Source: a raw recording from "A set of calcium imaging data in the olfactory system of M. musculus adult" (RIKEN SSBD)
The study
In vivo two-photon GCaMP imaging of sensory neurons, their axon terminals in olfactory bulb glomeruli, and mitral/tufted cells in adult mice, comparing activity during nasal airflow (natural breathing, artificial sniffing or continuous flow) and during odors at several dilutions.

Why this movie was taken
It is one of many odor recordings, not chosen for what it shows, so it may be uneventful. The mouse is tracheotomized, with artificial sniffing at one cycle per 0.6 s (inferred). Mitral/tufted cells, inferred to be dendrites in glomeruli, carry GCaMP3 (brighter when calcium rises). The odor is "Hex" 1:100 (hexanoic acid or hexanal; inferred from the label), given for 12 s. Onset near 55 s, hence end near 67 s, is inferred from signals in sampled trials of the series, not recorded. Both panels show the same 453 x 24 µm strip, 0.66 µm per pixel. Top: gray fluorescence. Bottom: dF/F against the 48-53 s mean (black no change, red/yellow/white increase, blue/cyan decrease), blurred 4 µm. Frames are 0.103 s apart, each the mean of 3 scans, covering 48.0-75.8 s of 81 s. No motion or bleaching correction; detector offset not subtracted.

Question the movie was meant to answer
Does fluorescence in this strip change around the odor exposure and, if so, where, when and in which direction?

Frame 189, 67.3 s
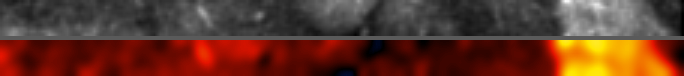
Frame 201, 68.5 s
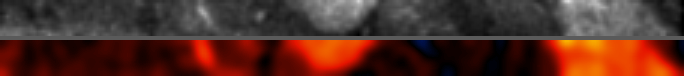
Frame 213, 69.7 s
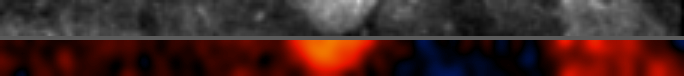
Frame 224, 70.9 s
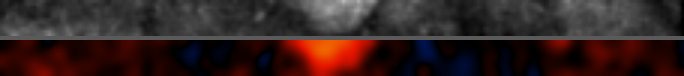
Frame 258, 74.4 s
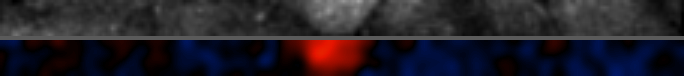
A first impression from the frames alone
The central glomerulus skips a sniff at odor end, then pulses with each sniff for over 8 s. Seen: it sinks almost to baseline at 67.5 s with one expected pulse missing. It restarts at 67.8 s, reaches about 40% peaks at 68.4-69.7 s and is still pulsing weakly at 75.8 s, while neuropil on both sides is quiet. Its pulses are several times the resting sniff swing. Inference: the silence followed by growth is not plain washout, which should only decay. Brief inhibition at offset (perhaps driven by the far-end surge or by short-axon cells) followed by unmasked low-concentration odor drive, or a lasting gain in the response to airflow, would fit better.

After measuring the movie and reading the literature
Glomerulus skips one sniff, then pulses again
When a strong odor stopped, one olfactory bulb glomerulus missed one sniff and then pulsed with every sniff for at least 8 seconds in four of four trials, while tissue on both sides stayed quiet; the pulses exceeded the resting ones in three of the four, and the cause is untested.

What is untested comes first: odor was not measured, and there are no blank-valve, weaker-odor, axon-terminal or changed-sniff recordings among these files. The cause therefore stays open. The sample is one glomerulus in one field, four trials.

What is seen is firm. During a 12 s strong odor the glomerulus bursts on every 0.6 s artificial sniff. At odor end it does not simply fade. In the main movie the last odor pulse (66%) is followed by a smooth decay to 8% with one pulse missing; pulses return two cycles later, reach 51%, and are still visible at 75.6 s. All 4 of 4 trials skip the sniff, recover, and grow over the next few sniffs. An injected resting pulse would have been detected; none is there in three trials and about a quarter of one in the main movie. The tissue on both sides is nearly silent afterward. Returning pulses are 2.2-3.0 times the resting swing in 3 of 4 trials, and no larger than rest in FOV2_1. The first reader's amplitude wording is narrowed accordingly.

Motion, frame averaging, saturation and duplicated frames cannot make rhythmic pulses in a single glomerulus. The excerpt ends before the pulsing does.

I favor, at about 45%, residual odor driving a sensitive glomerulus as it recovers from suppression or desensitization. It responds first at odor onset in 4 of 4 trials, by about 30-55 ms among six regions, even when each is scaled to its own peak, and sensitive mitral/tufted glomeruli are known to be restrained at high concentration. Two of my own supports failed. Pulse timing after odor looked intermediate between airflow and odor timing, but a 0.003 Hz change in the assumed sniff clock removes the shift, and the epochs do not agree on the clock. And its decline during odor is matched by other regions. A lasting airflow gain in this glomerulus (about 22%) or a circuit after-response (about 22%) is therefore not excluded; FOV2_1 fits simple return of the resting airflow response.

Inhibition from the far-end surge, suggested by the first reader, fits poorly: the surge rises in the skipped sniff in 4 of 4, but central pulses return when it is highest, also in 4 of 4. The neighbors show no pulse in the skipped sniff either, so what singles out this glomerulus is the return, not the gap.

The likely source paper could not be opened. The nearest paper opened reports 28 of 500 mitral/tufted glomerular measurements with ON and OFF responses. What may be new is the skipped sniff followed by sniff-by-sniff regrowth. Late activity rises with file number (6, 18, 24, 26%), which, if chronological, fits odor build-up and sensitization equally.

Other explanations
1. Lasting change in this glomerulus's response to airflow, no odor left: about 22%. For: in FOV2_1 the size and column profile match rest; phase is compatible. Against: raised troughs in three trials. The far-right glomerulus's resting swing goes the other way (9-12% to 5-7%), so it is not bulb-wide.

2. Circuit after-response, release from or rebound after inhibition: about 22%. For: ON plus OFF M/T glomeruli are published and release of inhibition is proposed. Against: it must last over 8 s and still needs a sensory drive each sniff, so it overlaps rival 1 and the favored account.

3. Far-right surge inhibits the central glomerulus: about 6%. For: the surge region rises in the skipped sniff in 4 of 4. Against: in 4 of 4 central pulses return in the very sniff when the surge mean is at its highest (82-84%).

4. Plain washout with slow indicator decay: about 2%. Against: growth in 4 of 4.

5. Motion, focus, frame or display artefact: about 1%.

6. Other or mixed: about 2%.

Separate question, the gap alone: a valve-switch change in one sniff's airflow, or the ordinary suppression of all airflow responses after strong odor, remains open, since the left and right neighbors show only decay then. Against a lost airflow sniff: the far-right glomerulus rises in that sniff in 4 of 4. No blank-valve trial exists here.

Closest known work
Nearest: PMC8474650 (passages opened). Two-photon M/T glomeruli in mice; 438 of 500 measurements return to baseline after odor, 28 of 500 have both ON and OFF responses, not seen in input. Same: an M/T glomerulus excited by odor and again after it. Left as new: one fully skipped sniff, then sniff-by-sniff regrowth, under artificial sniffing; not in the passages read.

PMC13066794 (passages opened): M/T glomerular OFF responses lasting seconds, largely anticorrelated with ON, attributed to release of inhibition. Differs: here the same glomerulus is strongly ON and active again, resolved by sniff.

PMC11908152 (passages opened): sensitive M/T glomeruli respond less at high concentration. Differs: offset words gave no match.

PMC6397952 (passages opened): some M/T cells signal concentration decreases between sniffs. Differs: steps, not persistent pulses.

PMC8059884 (passages opened): glutamate onto M/T dendrites returns slowly to baseline in some glomeruli. Differs: no gap.

PMC3578271 (passages opened): OFF juxtaglomerular cells. Differs: other cells.

PMC7378796 (passages opened): sniff-locked calcium signals in bulb neurons. Differs: nothing on odor offset in the passages read.

PMC3761593 (Patterson 2013, odor afterimage): not open, known by title and citation only.

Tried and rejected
- Phase as proof of odor drive: withdrawn; depends on a 0.003 Hz choice of sniff clock.
- Decline during odor as a mark of high sensitivity: withdrawn; other regions decline as much.
- Onset lead from an absolute threshold: repeated with each region's own peak; central still first in 4 of 4.
- Resting pulse hidden in the decay: rejected in 3 of 4; about a quarter possible in the main movie.
- Motion, duplicates, saturation: do not explain pulses.
- Separate dendritic subset after odor: post-odor map correlates 0.46-0.69 with the odor map; unresolved, not claimed.
- Bulb-wide airflow gain: the other glomerulus measured with a clear resting swing loses it.
- Far-right surge as silencer: central pulses resume at its highest sniff, 4 of 4.
- Trend across files: n = 4, order unknown; a lead only.

